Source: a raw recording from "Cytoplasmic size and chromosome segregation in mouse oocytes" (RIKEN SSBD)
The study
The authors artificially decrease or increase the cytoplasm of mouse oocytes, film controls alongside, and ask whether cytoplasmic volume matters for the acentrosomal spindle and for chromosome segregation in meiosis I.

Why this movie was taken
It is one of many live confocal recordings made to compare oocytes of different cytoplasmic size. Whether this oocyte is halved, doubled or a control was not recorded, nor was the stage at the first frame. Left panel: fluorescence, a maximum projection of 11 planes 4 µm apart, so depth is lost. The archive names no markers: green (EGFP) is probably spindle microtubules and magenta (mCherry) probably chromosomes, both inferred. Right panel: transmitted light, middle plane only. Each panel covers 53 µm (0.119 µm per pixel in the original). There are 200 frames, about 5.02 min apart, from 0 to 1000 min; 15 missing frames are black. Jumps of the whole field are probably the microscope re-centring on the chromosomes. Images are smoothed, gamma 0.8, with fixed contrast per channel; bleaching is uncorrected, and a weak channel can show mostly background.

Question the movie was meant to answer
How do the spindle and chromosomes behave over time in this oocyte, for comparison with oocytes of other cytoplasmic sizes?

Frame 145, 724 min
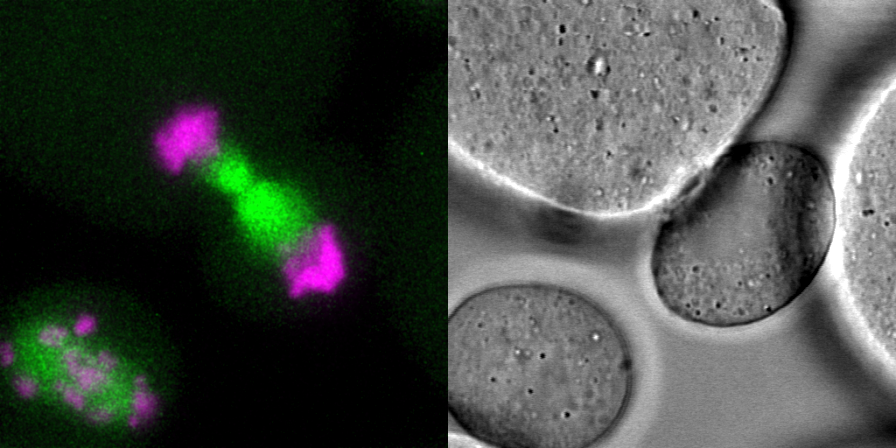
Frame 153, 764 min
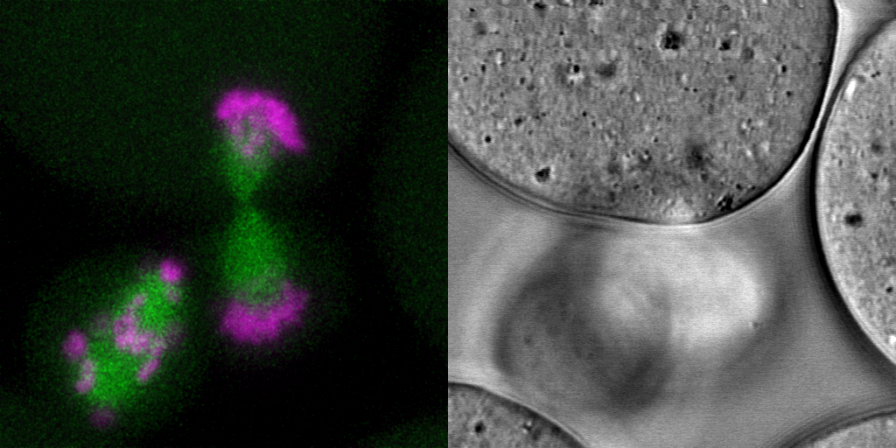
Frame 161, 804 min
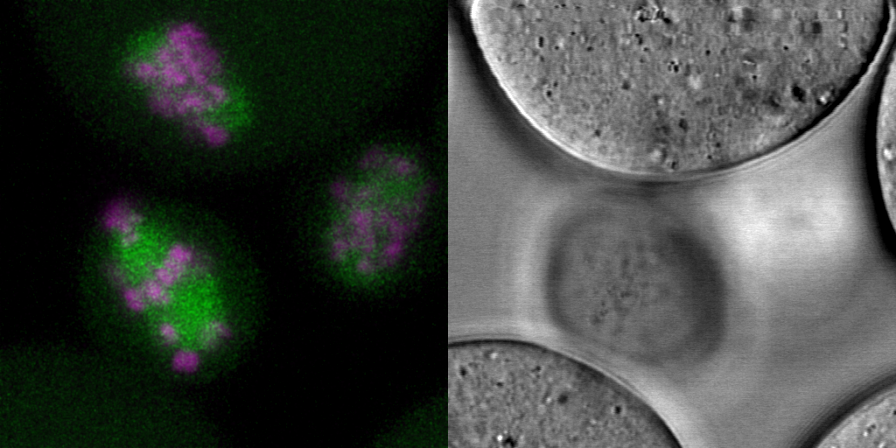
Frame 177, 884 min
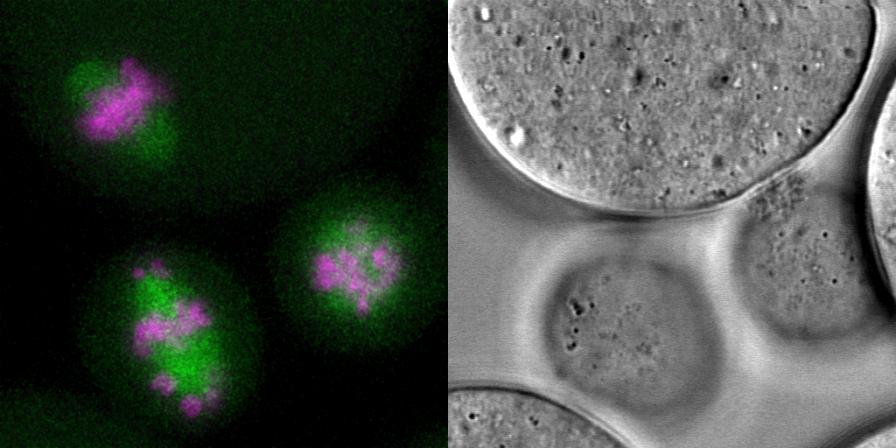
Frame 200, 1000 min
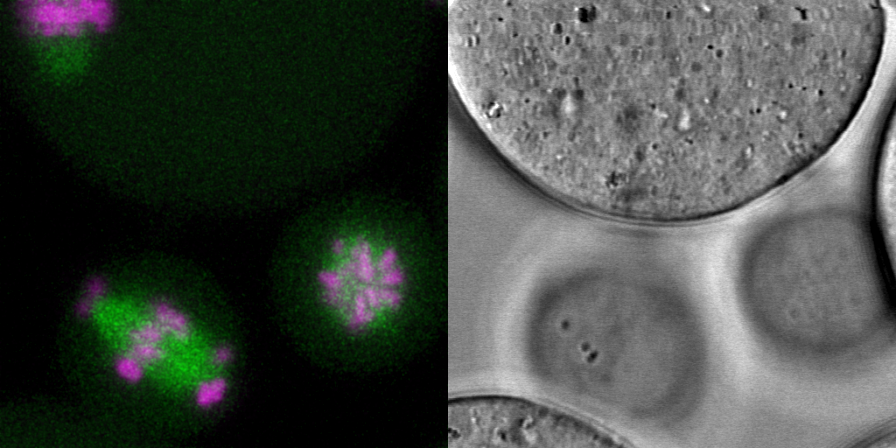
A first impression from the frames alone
The spindle in the tiny cell looks as large as, and brighter than, the spindle in the far larger oocyte. Seen: in shared frames from 854 min (clearest at 884–970), the small cell's spindle has denser inferred microtubule signal than the oocyte's. Its polar chromosomes span about 18 µm, against an oocyte spindle about 15 µm long at 884 min. The oocyte nevertheless has the tighter plate. Established: in many embryonic systems spindle size falls with cell size below a limit. Inference: the polar body may have inherited more tubulin, microtubule nucleators or midzone microtubules than its volume predicts, or chromatin mass may set spindle size here. Depth in the stack could contribute to the brightness difference.

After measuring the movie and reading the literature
Tiny cell's spindle rivals an unrelated egg's
One small cell, probably a polar body with about one-twelfth of a nearby egg's volume, holds a spindle slightly longer and about twice as bright, but it is not that egg's sister, and of three true sister pairs measured only one polar body was the brighter.

Two tests the claim needs could not be run: 3D spindle size and depth-corrected polymer in true sister pairs. A third, repetition in sister pairs, mostly came out against it. In three sister pairs, the polar body's spindle signal exceeded the oocyte's in one (19 of 19 frames, 1.55-fold) and fell below it in two (0.87-fold, later 0.6-0.7, and 0.60-fold).

What the reader saw is nevertheless there, in one pair of cells. A probable polar body about 21 um across holds a bipolar spindle 16.8 um long in projection; an oocyte about 49 um across, roughly twelve times its volume, holds one of 15.0 um. In all 26 shared frames the small cell's spindle is brighter, about 2-fold, and longer at two of three thresholds; at the strictest it is longer in 23.

These two cells are not sisters. The oocyte is still joined to another small cell while the bright one already stands apart. The oocyte's true sister is brighter than the oocyte but shorter in 16 of 19 frames, perhaps because it is seen end-on. So this movie gives no sister pair with a clearly longer polar-body spindle. In another movie the polar-body array is longer in 13 of 15 frames, but it is diffuse and fills an elongated cell.

The images are maximum projections of planes 4 um apart, smoothed and without depth correction. Tilt could shorten any spindle, and stack position changed the sister's brightness two-fold. Equal red signal from sister chromosome sets inside and outside the oocyte argues against strong red dimming, but green scattering and parent-specific reporter levels remain possible, and the bright cell's lower chromosome signal hints at a parental difference. Projection and optics could therefore have produced part of the contrast.

The proposed inheritance was partly seen: the polar-body side of the midzone held more total green in four of four divisions, though not always at higher density. It did not predict the outcome, since two of those polar bodies ended dimmer. Cause is untested. My inference is that projected spindle extent depends weakly on volume, with brightness set by several factors.

The nearest paper opened argues from mouse-pig nuclear exchange that cytoplasmic composition, not volume, sets meiotic spindle size. A polar-body comparison would be a small new case of that kind; I found none in a limited search. The source paper itself could not be read beyond its abstract. Marker identities, polar-body status and the bright cell's parent remain inferred.

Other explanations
1. Parent-to-parent difference in reporter or state. FOR: L and U are not sisters; L's chromosome magenta at frames 141-153 sums to about 190-320 against 420-550 for each of U's and S's compact sets, up to frame 152, which could mean different expression (or only spread chromosomes). AGAINST: non-spindle green is similar; S also exceeds U. Sole cause of L-U: 15%; contributor: about 50%.

2. Depth, stack position or scattering. FOR: S doubled in both channels within 7 frames; U's spindle lies under thick cytoplasm and green may scatter more than red; magenta is not calibrated between parents. AGAINST: sister chromosome sets inside and outside the oocyte were equally bright in red at telophase (248 and 230, frame 143); L is steady through focus changes; MII spindles exceed polar bodies in L4 and L6. Main cause: 15%.

3. Projection and tilt. S's rosette suggests an end-on view, shortening it and thickening it along z. L and U show axes in plane. Main cause of L-U: 8%.

4. Persisting midzone microtubules: the excess share is real, but it did not predict brightness in L4 or L6. 7%.

5. L is a fragment, not a polar body: its extrusion was not followed continuously. 5%.

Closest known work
Nearest opened: PMC4728387 (passages read). Mouse-pig germinal-vesicle exchange concludes that ooplasmic components, not cytoplasmic volume, set meiotic spindle size. Same: weak dependence on volume in mammalian meiosis. Different: interspecies oocytes, no polar-body comparison in the passages read. Left as new: a live polar-body against oocyte comparison, positive for brightness in 1 of 3 sister pairs.

PMC7253481 (passages read): same laboratory, EGFP-Map4 and H2B-mCherry; MII cytoplasm has more Prc1 and supports kinetochore-independent bipolar assembly. Supports the inferred markers; no polar-body comparison in the passages read.

PMC7341875 (passages read): half the anaphase spindle is pushed outside the oocyte boundary; spindle length affects polar-body size. No later polar-body spindle in the passages read.

PMC4757572 and PMC12800424 (openings only): nuclear-cytoplasmic balance and spindle length; DNA-to-cytoplasm ratio in mouse embryos.

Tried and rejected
L as U's polar body: rejected by following frames 138-166. Midzone inheritance as sufficient: rejected by L4 and L6. Uniform depth dimming: made unlikely, not excluded, since magenta is not calibrated between parents. Length as a threshold effect: L exceeds U at 25 and 50% in all 26 frames and at 75% in 23. Not resolved: whether L came from the first or the lower-left oocyte; S's diameter (segmentation failed). Not runnable here: 3D length and volume, depth-matched intensity, tubulin staining.

